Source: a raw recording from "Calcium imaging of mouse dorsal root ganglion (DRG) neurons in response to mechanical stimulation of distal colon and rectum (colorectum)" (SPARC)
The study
Mouse colorectum, spinal nerves and attached DRGs (T12 to S1) are kept alive ex vivo. The authors apply distension, mucosal shear and chemical stimuli to the colorectum and image the ganglia to characterise its sensory neurons and map where they lie.

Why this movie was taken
It is one of many recordings across mice, ganglia and stimuli, not chosen for what it shows. It films the L6 DRG of a female mouse (16.7 weeks, saline group); the file name indicates mucosal shear (fluid flow along the lining). VGLUT2 sensory neurons express GCaMP6f, brighter when calcium rises; only a small share of a ganglion's neurons serve the colon. Top: widefield fluorescence, reduced in size. Bottom: same field, aligned, showing each spot's rise over baseline relative to its surroundings (black none, white 7%), lightly smoothed; field-wide changes are hidden, and focus shifts, movement or debris can also light up. Rings or crescents there during shifts are probably dust. 175 frames, 0 to 34.8 s, one kept in 12, so brief events may be missed. Stimulus onset and scale are not recorded; the record's stated frame rate and pixel size do not fit this file.

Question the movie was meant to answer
Do any neurons in this ganglion change calcium during mucosal shear, and if so which, when and for how long?

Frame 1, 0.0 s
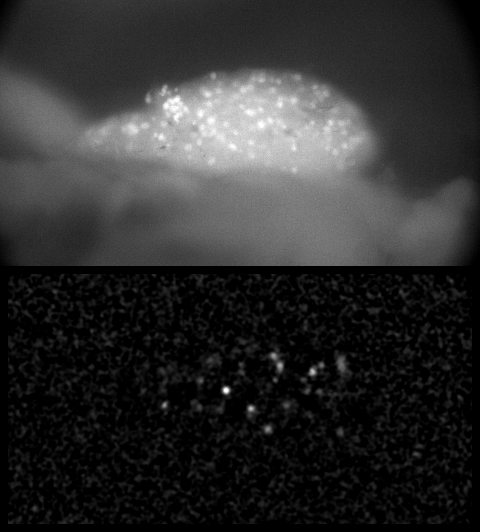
The L6 ganglion holds the cell bodies of sensory neurons whose single axon splits, one branch running out through the spinal nerve to peripheral tissue and the other toward the spinal cord. The VGLUT2 neurons carrying GCaMP6f appear as scattered bright round somata in the dome-shaped ganglion, with dimmer tissue, probably nerve or root, flanking it. A tight group of very bright somata near the tapering end may hold high resting calcium or simply more sensor, since raw brightness cannot separate the two.

In the few cells that serve the colorectum, flow along the lining should deform mucosal endings and open mechanically gated channels. In sensory neurons generally, the resulting spikes travel up the axon and can invade the soma, where voltage-gated calcium channels admit calcium; GCaMP6f reports that entry with a slower decay than the spike itself.

Already, one compact, soma-sized spot in mid-ganglion stands well above its baseline, with about half a dozen weaker ones around it. These neurons may be firing spontaneously, recovering from earlier activity, or already responding to shear, whose onset is unknown. Early bleaching or a small focus difference could also raise some of the fainter spots, so their time course must decide.

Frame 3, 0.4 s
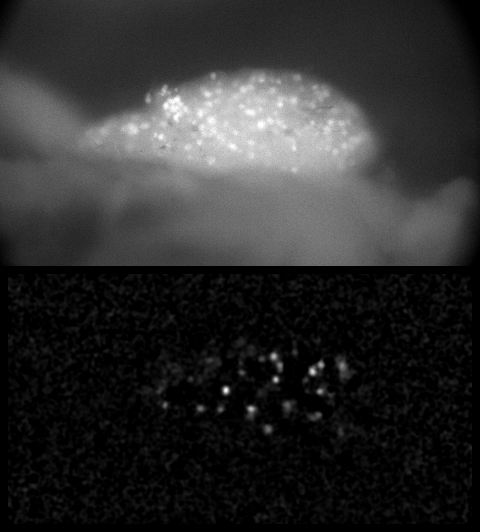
The neuron with the strongest signal in mid-ganglion keeps its calcium elevated, dimming only slightly over 0.4 s. That fits a soma clearing calcium after earlier spikes, or continued low-rate firing; so short a stretch cannot distinguish them. Most of its weaker companions also hold their level.

A few other soma-sized spots strengthen gradually over the interval, most clearly one just below the pair near the upper edge and one toward the blunt end, with fainter gains on the tapering side. Mucosal afferents recruited by shear could do this, but the gains are small and nearly simultaneous across scattered cells, and the one at the blunt end is crescent-shaped, so dust or a cell out of focus may contribute there. A shift of the whole ganglion is a poor explanation, because it stays still to within about 1% of a soma's width. I would not yet call any of these a shear response; a calcium transient in one neuron should rise and decay independently of its neighbours.

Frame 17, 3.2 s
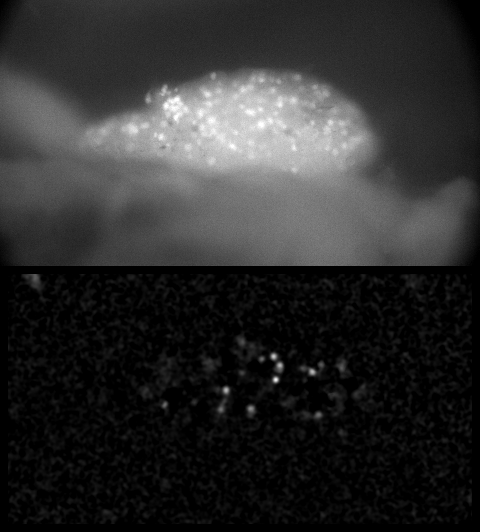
The neurons now part ways, as cells with independent calcium would. The soma just below the pair near the upper edge brightens between 0.8 and 1.4 s, to about 12% above its resting level, and then holds to 3.2 s, while the lower cell of the pair climbs more slowly. Repeated spikes adding calcium faster than pumps and mitochondria remove it could produce such a plateau. The ganglion itself stays almost motionless, so a shared shift of the two neighbours is unlikely.

The mid-ganglion neuron that began strongest loses nearly half its signal by 1.6 s, then climbs again to a smaller peak near 2.4 s before easing. Clearance after earlier spikes probably explains the fall, and renewed firing the second rise. Two weaker spots along the lower ganglion fade to near background, so they look like leftover activity or early bleaching. The spot low toward the blunt end loses its crescent shape, peaks as a compact soma-sized signal at 2.0 s and is nearly halved by 3.2 s, without leaving its place. A short burst of spikes is now the more likely cause there.

The upper soma is the best candidate so far; without a known onset, it cannot be tied to shear.

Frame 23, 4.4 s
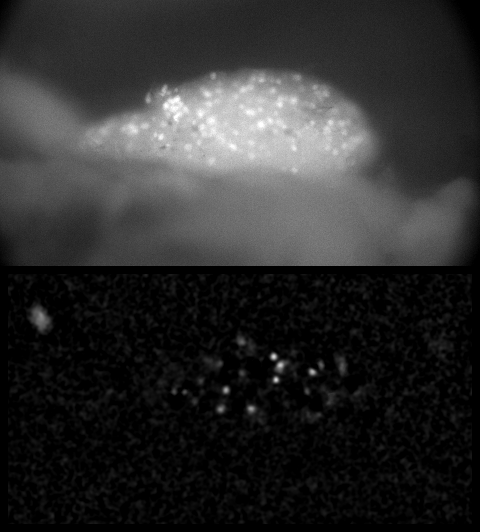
The mid-ganglion neuron that began strongest takes up calcium once more. Its signal climbs from about 8% to nearly 11% above rest between 3.0 and 3.6 s, then eases back by 4.4 s, so sparse repeated firing probably sustains it. The pair near the upper edge stays raised. The soma just below the pair, my best candidate, leaves its plateau at about 3.4 s and loses roughly a fifth of its signal by 4.4 s, as calcium clearance would produce once spiking slows. Neither change has a stimulus time to match.

The weaker signals are harder to read. A faint spot on the tapering side fades by about 4 s, and the one low toward the blunt end keeps fading into a diffuse haze. Two specks appear on the tapering side at 4.4 s. They lie near dark marks, so dust is possible, but the somata around them do not shift measurably. The patch drifting outside the ganglion is probably floating debris, and similar material passing above the ganglion could redraw the haze.

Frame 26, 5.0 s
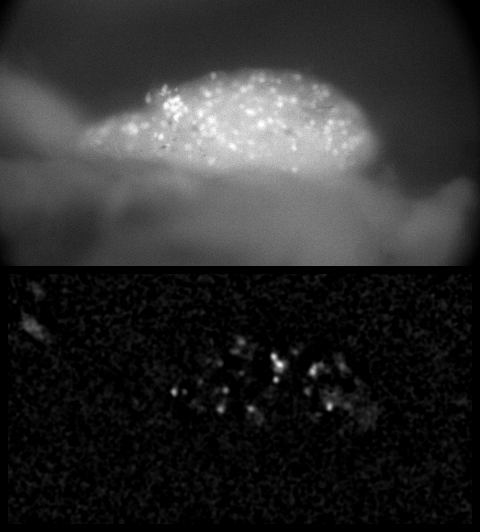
A neuron low toward the blunt end probably begins a burst of spikes here. Its signal emerges within the surrounding haze from about 4.8 s and stands some 8% above rest by 5.0 s, a rise steep enough for calcium entering through voltage-gated channels. The ganglion does shift very slightly, but by only about 1% of a soma's width, far too little to create such a change.

Near the upper edge, the lower cell of the pair brightens and spreads until it almost joins the upper cell. Calcium in one firing neuron should not change its outline, so a second cell beside or beneath it may be contributing. The soma just below the pair keeps its own place and loses a little more signal. The mid-ganglion neuron that began strongest also fades, consistent with continued clearance.

One of the tapering-side specks I called dust strengthens to about 8% while its companion rises and then weakens. Calcium entry could produce such a climb, but dark marks lie close by, so dust is not excluded. A decay in place would help to decide. Neither rise is yet evidence of shear activation.

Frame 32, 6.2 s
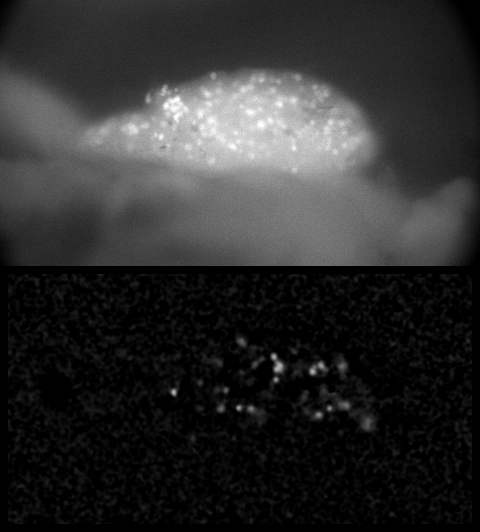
The neuron low toward the blunt end completes a brief calcium transient. It peaks at 5.2 to 5.4 s, about 11% above rest, then loses nearly half of that by 6.2 s, in place. In recordings from this kind of preparation, GCaMP6f in ganglion somata usually returns to baseline within 1 to 2 s of spiking (PMC6513768), so a short burst explains the fall well. A neighbour that was bright near 2 s begins to rise again as this one fades, as two cells firing independently would, while the haze around them breaks up.

Another neuron joins in the lower mid-ganglion. A compact spot climbs from about 5.0 s and reaches a plateau by 6.0 s, while the ganglion hardly moves; repeated spikes could hold calcium at that level. The tapering-side speck also stays strong after its companion fades by 5.4 s, though dark marks nearby leave dust possible.

In the upper group, the lower cell of the pair peaks near 5.2 s and then separates from its neighbour, and the soma just below the pair continues its slow decline. None of this can be tied to shear without an onset.

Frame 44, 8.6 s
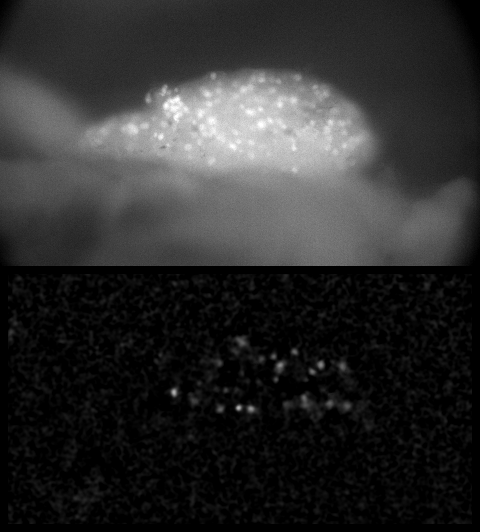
Most of the active-looking neurons hold or slowly lose calcium signal here. The clearest loss is in the soma just below the pair near the upper edge, which falls from about 7% to 4% above rest by 7.8 s and then levels off. The strongest soma of the upper group also dims in place over about 2 s, while a small neighbour beside it strengthens until about 7.8 s and then weakens. Clearance of calcium after firing could account for both slow falls. The two low blunt-end neurons return toward rest as well, the second after a weak peak near 6.4 s, and the patch along the blunt edge disappears by 8.6 s. The ganglion stays nearly still, so settling or refocusing is unlikely to shape these falls.

The tapering-side speck and the compact lower mid-ganglion spot stay strong, both about 9 to 10% above rest. Continued spiking could sustain them. The lower spot is the more convincing neuron, since it rose in place; the speck lies near dark marks and the very bright soma cluster, so some doubt remains. A faint spot emerging near the upper edge from 7.4 s is too small to call. Nothing here can be matched to shear.

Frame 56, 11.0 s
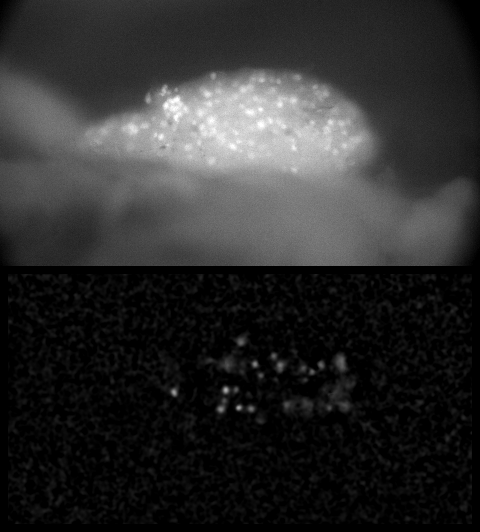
The mid-ganglion neuron that began strongest now fires again, giving the cleanest calcium transient so far. Low but not fully recovered at 8.6 s, about 4% above rest, it climbs through 9.0 and 9.4 s, peaks at about 12% around 9.8 to 10.2 s, then loses much of that rise by 11.0 s, without moving or spreading. The three compact spots just below it stay nearly steady during the climb, so a local shift is unlikely. A short burst of spikes invading the soma probably opened voltage-gated calcium channels, with pumps and buffers, along with the sensor's own slow kinetics, shaping the fall. Since the same cell was already raised at the start and peaked again near 2.4 and 3.6 s, it looks like a neuron firing in repeated bouts. Shear could have triggered this one, but repetition from the first frame also suits spontaneous firing.

A small spot above this neuron also rises, peaking near 10.6 s, but much more weakly. By 11.0 s, faint signals strengthen beside and below the transient, while patches near the upper edge and blunt end become diffuse. A dark streak is sharper at the blunt end, so debris probably explains the haze there.

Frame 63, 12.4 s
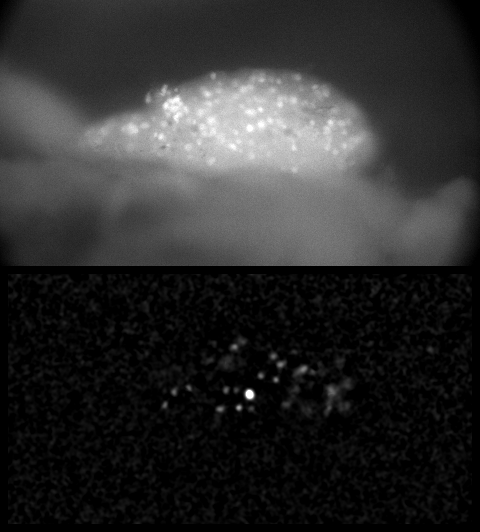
One mid-ganglion neuron now fires strongly, giving by far the largest calcium rise so far. It begins as a faint soma at about 11.0 s, strengthens a little by 11.6 s, then passes the 7% ceiling by 12.0 s and stays there through 12.4 s. The raw image saturates too, so the peak in the middle of the soma is hidden in both. The cell becomes plainly brighter in the raw fluorescence, in place and with a compact outline, while nearby somata hold or dim. Movement would not brighten a single cell so selectively. A few spikes followed by a faster burst, loading calcium through voltage-gated channels, could explain the slow foot and steep climb.

A second neuron rises almost with it. The soma just below where the upper pair lay, raised in the first seconds and nearly recovered since, jumps from about 3% to 8% above rest between 11.2 and 11.6 s, peaks at 11.8 s and is already falling by 12.4 s. Two onsets within half a second could reflect one shared stimulus, but a pair is too few to exclude coincidence.

Neither is the neuron that peaked near 10 s, which lies a short distance toward the tapering end and keeps fading. Spontaneous firing remains possible without a stimulus time; the blunt-end haze still rearranges, perhaps with drifting debris.

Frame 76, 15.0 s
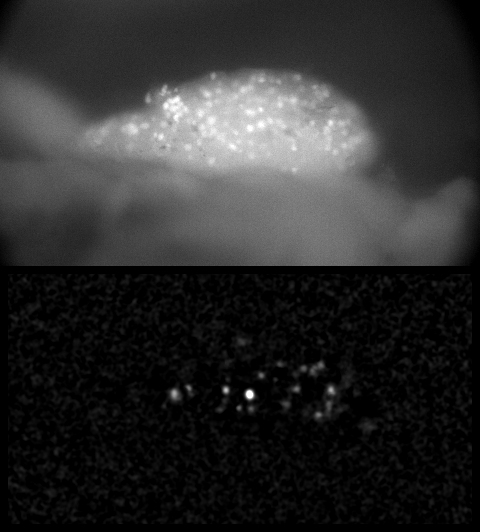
The mid-ganglion neuron that fired at about 12 s keeps its calcium very high but is probably already past its peak. Its centre is saturated through 15.0 s, yet the unsaturated rim of the soma peaks near 13.0 s and loses about a fifth of its rise by 15.0 s. In this kind of preparation GCaMP6f usually recovers within 1 to 2 s of spiking (PMC6513768), so such slow decline suggests that firing continues at a lower rate rather than ending with one burst. About 3 s of strong signal in one stationary soma is the best evidence yet of real activity, though still not tied to shear.

On its tapering side, the neuron that peaked near 10 s fires again. Its signal climbs from 13.4 s, reaches about 11% above rest near 14.6 s and eases slightly, while its faint partner fades. That divergence favours another burst in one neuron over a shared shift.

The speck beside the very bright cluster, raised since the early seconds, dips around 13 to 14 s and then jumps back at 14.6 s, enlarging by 15.0 s. A streak crossed beside it at 13.2 s, so passing debris may have dimmed it for a moment. The neuron low toward the blunt end, bright near 2 s, also rises again, peaking near 14.4 s.

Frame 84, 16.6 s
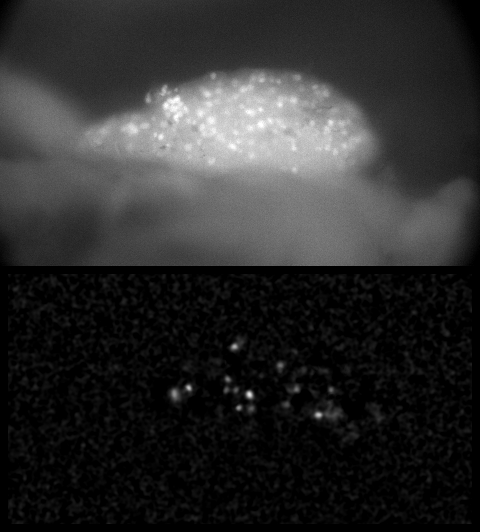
The mid-ganglion neuron that fired at about 12 s is now clearing its calcium. Its signal narrows while staying near the 7% ceiling until about 16.0 s, then falls below it by 16.6 s, when the soma has also lost its prominence in the raw fluorescence. Firing has probably slowed or stopped, leaving pumps and mitochondria to remove calcium, with GCaMP6f's own decay adding to the lag. More than 4 s of strong elevation in one fixed soma, with a return under way, makes a real transient more convincing; without a stimulus time it could still be shear-evoked or spontaneous.

The tapering-side neuron that peaked near 14.6 s keeps fading, consistent with a burst ending. Just above it, another mid-ganglion soma begins to rise slowly from about 14.8 s, a gentler climb that low-rate firing could produce.

A compact spot near the upper edge jumps up between 16.0 and 16.6 s, and the neuron low toward the blunt end, quiet from about 9 to 13 s, strengthens again. Both grow beside shifting haze, but the ganglion itself does not move measurably. Calcium entry is therefore the better explanation, especially for the blunt-end cell, which has already risen and decayed in the same place.

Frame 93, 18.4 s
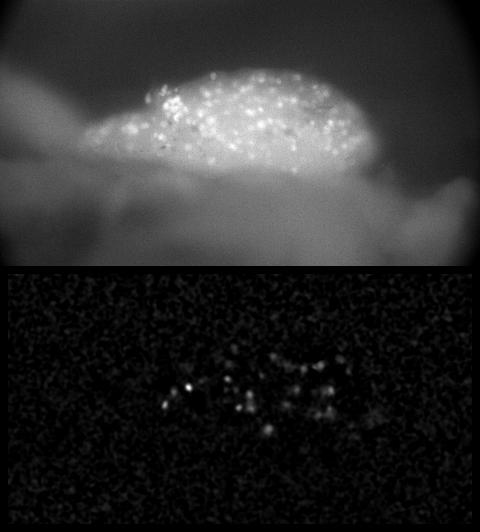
The mid-ganglion neuron that fired at about 12 s has cleared most of its calcium. After a small rebound near 17.2 s, perhaps a few last spikes, its signal falls steadily in place to roughly the level of its dim companions by 18.4 s. Spiking has probably stopped or become sparse, so pumps and buffers now outpace any entry. With about 6 s between steep rise and near-return, this is a complete transient in one neuron, still without a stimulus time to tie it to shear.

Both spots left open at 16.6 s, near the upper edge and low at the blunt end, peak near 16.8 s and lose much of their signal by 18.4 s. Arcs appear across the upper blunt end meanwhile, but the somata hardly shift, so clearance after brief firing fits these falls better than movement.

A rounded, soma-sized signal emerges low in mid-ganglion from about 17.6 s and grows through 18.4 s, at a site that was also raised when the film began. A deeper neuron may be firing again. The soma rising slowly on the tapering side of mid-ganglion reaches about 7% above rest, and a compact spot beside the very bright cluster, climbing since about 12 s, comes to a peak near 18.2 s.

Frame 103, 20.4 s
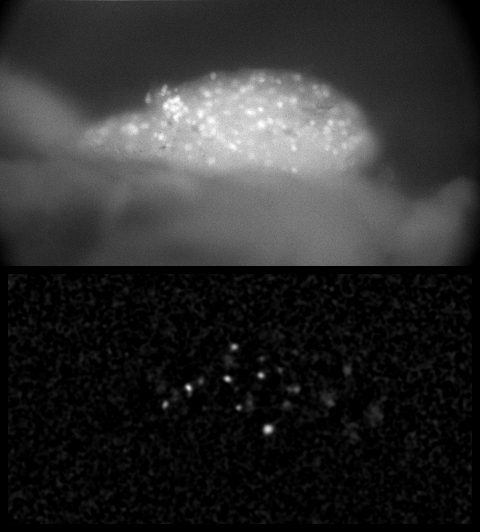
The rounded soma low in mid-ganglion is probably a neuron with slowly accumulating calcium. It strengthens almost continuously in place through 20.4 s, about 2.8 s after it emerged, while weaker somata just above it hold or fade. Repeated low-rate spikes, each admitting calcium before the last load is cleared, could produce so gradual a climb, in contrast with the steep burst near 12 s. Focus drift is unlikely to act on this cell alone, since the brightest resting somata stay steady; its decay will still matter.

Other neurons join it. A mid-ganglion soma builds from 18.4 s and peaks at about 20.0 s, and the spot near the upper edge that was bright near 16.8 s jumps up again between 19.6 and 20.0 s. The soma that began its slow climb near 15 s continues to about 10% above rest, and the compact spot beside the very bright cluster stays near its highest level. The row along the upper blunt end disperses together by 19.4 s, which may be haze or debris clearing, for the ganglion does not shift then. Staggered rises favour independent firing over one shared movement, but do not establish shear as the cause.

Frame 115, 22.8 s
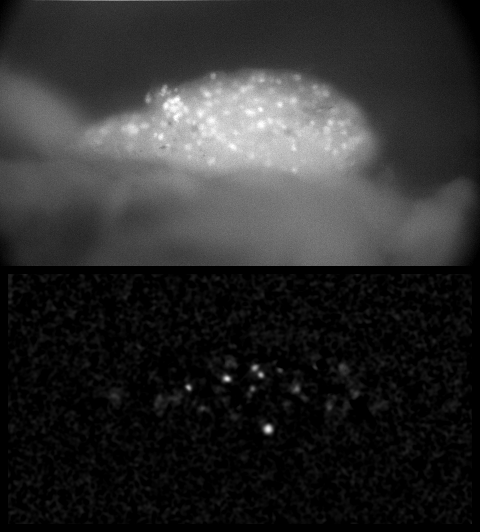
The rounded soma low in mid-ganglion now holds its calcium on a plateau. It stops climbing by about 20.8 s, then stays compact and fixed through 22.8 s, weakening at most slightly. Calcium entry from repeated spiking probably now balances removal by pumps and buffers. Its steadiness while signals elsewhere change makes focus drift less likely, though a decay would still be needed to complete the case.

The mid-ganglion soma on its tapering side, rising slowly since about 15 s, now stands out as the stronger of the two. It strengthens in place to almost 14% above rest near 22.0 s and eases to about 11% by 22.8 s, as further spikes on top of sustained firing might produce.

The spot near the upper edge loses most of its signal by 22.0 s, ending a second brief rise of its own. The neuron that fired at about 12 s shows a weak rebound, peaking near 21.6 s at about 4%, so it may still fire occasionally. The speck beside the very bright cluster slowly weakens. Haze and a dark patch change at the blunt end, but the somata stay in place, so drifting debris is the likelier cause there. No onset time links any of this activity to shear.

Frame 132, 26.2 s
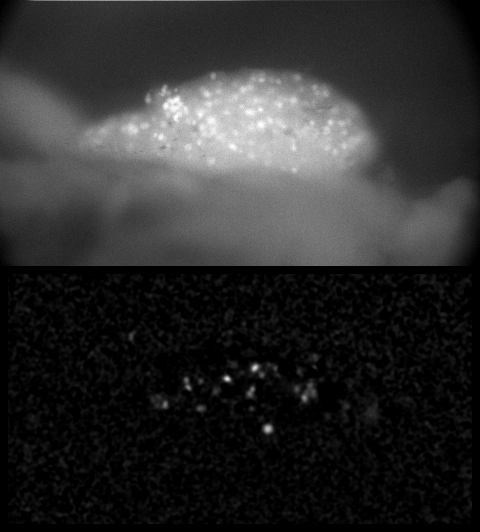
The rounded soma low in mid-ganglion still holds its calcium for most of this interval, now about 5 s into its plateau. It stays compact and fixed, then loses about a quarter of its signal between 25.2 and 26.2 s, which is probably the start of clearance. Repeated spikes must have supplied calcium about as fast as pumps removed it until then.

The mid-ganglion soma on its tapering side strengthens again, peaking around 24.4 s at about 15% above rest, then weakens in place by 26.2 s. Continued firing with an extra burst could explain that, and its rise is now larger than that of its rounded neighbour. Of the pair near the upper edge, the upper soma builds steadily to about 11% by 25.8 s while the lower one wavers and fades, so the two behave as separate cells. The neuron that fired at about 12 s gives another small rebound near 24.0 s.

Toward the blunt end, a streak at 24.0 to 24.4 s gives way to a ragged clump, while faint spots near the very bright cluster rearrange. Debris or haze could redraw these, but the ganglion is still, so movement does not explain the compact somata. Nothing dates the shear.

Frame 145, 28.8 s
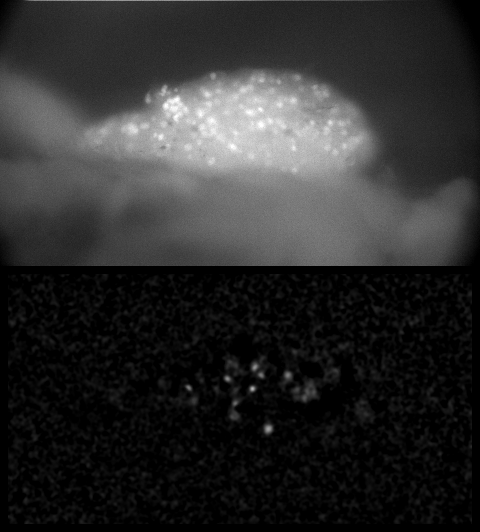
The neuron low in mid-ganglion is slowly clearing its calcium. From about 8% above rest at 27.0 s it drops to about 5% by 28.2 s, then recovers slightly and remains well above its surroundings through 28.8 s. Sparser spiking could lower the balance between calcium entry and removal in such steps. Neither the position nor the sharpness of the ganglion changes enough to account for the drop, so it is probably a true decline.

Other neurons change independently. The one that fired at about 12 s rises again to about 6% near 26.8 s, its largest rebound, and falls back by 28.0 s, as a few spikes would produce. Near the upper edge, the upper soma of the pair slowly dims while its lower neighbour returns, peaking near 28.0 s. The large slow response on the tapering side of mid-ganglion declines to about half its peak. A tapering-side spot stretches into a streak by 28.0 s, and an elongated signal appears beside a dark patch in mid-ganglion, so debris may still mask or reveal parts of the field.

A soma-sized spot toward the blunt end becomes distinct at 28.4 s and persists at 28.8 s. Calcium entry is plausible, but it emerges beside haze and deepening dark areas, and nothing dates the shear.

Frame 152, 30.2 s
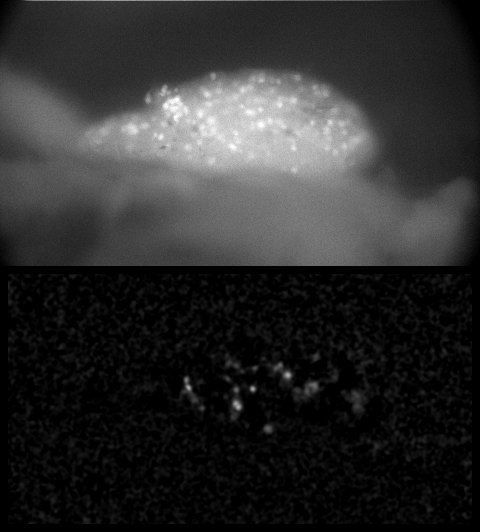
The neuron low in mid-ganglion continues to clear its calcium, giving the decay I was waiting for. It pauses at about two thirds of its plateau through 29.2 s, then fades in place to well under half by 30.2 s, keeping its round outline. Spiking has probably slowed further, letting pumps and mitochondria outpace entry. With a rise from about 17.6 s, a plateau of several seconds and a stepwise fall from about 25 s, this is a slower, more tonic response than the burst near 12 s.

The ganglion is still here, so focus and movement add little. From 29.0 s the lower mid-ganglion neuron that held a long plateau earlier in the film rises again, making one half of a tight doublet with a neighbour that has been building since about 27 s. The pair near the upper edge fades, and the tapering-side spot lengthens into a beaded streak, probably of several sources too close to separate.

The soma toward the blunt end, left open at 28.8 s, strengthens to about 7% above rest by 29.6 s and holds. A tail grows beside it from 29.8 s, but the soma itself was flat until about 27 s and rises smoothly, so calcium entry is now the better explanation. Shear still has no onset to match.

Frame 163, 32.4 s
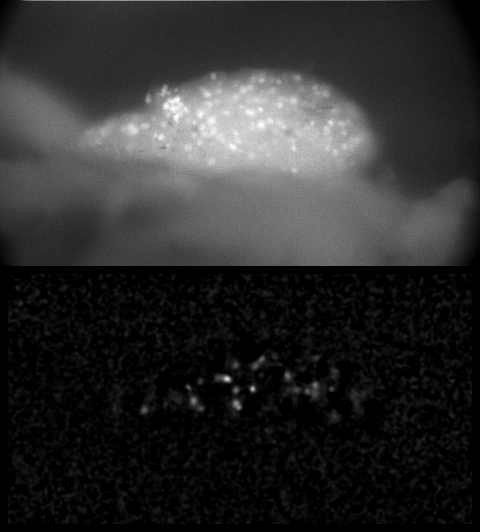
The neuron low in mid-ganglion has almost finished clearing its calcium. It pauses near 3.5% above rest until about 30.8 s, then fades in place to about 1% by 32.4 s, while the compact spots above it stay raised. Its fall has taken about 7 s since the plateau broke near 25.4 s, much longer than the last fall of the neuron that fired near 12 s, which lost most of its remaining signal in little over 2 s. Slackening spikes probably prolonged it, rather than slower pumps alone. The whole response lasts about 15 s.

The soma on the tapering side of mid-ganglion that peaked near 24.4 s now fires again. From about 4% it climbs from 31.0 s to about 9% above rest by 32.4 s, one of the brightest signals. It looks elongated as it grows, perhaps because a faint source lies beside it, but its centre stays at the earlier site.

The ganglion does drift slightly here, by about 2% of a soma's width. That may alter the edges of the tapering-side streak, whose lower end strengthens, but it is far too small to produce these somatic changes. The blunt-end soma left open weakens gradually, as clearance would predict. Nothing here dates the shear.

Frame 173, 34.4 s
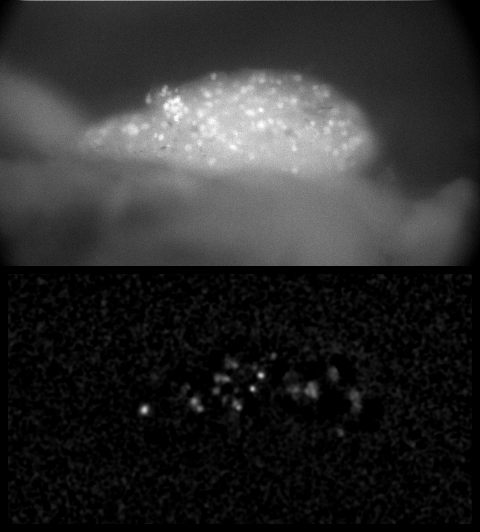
Two small sources brighten here, and calcium entry is the better explanation for both, though neither is complete. A mid-ganglion soma climbs from about 5% to 9% above rest between 32.4 and 33.4 s and then stays compact and fixed through 34.4 s, while the spot just below it hardly changes. It is the lower cell of the upper pair, which peaked near 20.0 s and returned to rest near 31 s, so this looks like another bout in the same neuron. Far on the tapering side, a faint spot first weakens, then jumps between 33.0 and 33.4 s and keeps strengthening as a compact, soma-sized source. It has no obvious bright soma beneath it and lies near dark marks, so dust is still possible. However, the site had been flat until about 31 s and the spot does not move.

The mid-ganglion soma that peaked at 32.4 s weakens again to about half that level, as a short burst ending would produce. Dark areas widen at the blunt end, and the ganglion shifts by only about 2% of a soma's width around 33.4 s, too little to imitate these rises.

Neither new rise has time to show a decay, and without an onset time shear cannot be named as their cause.

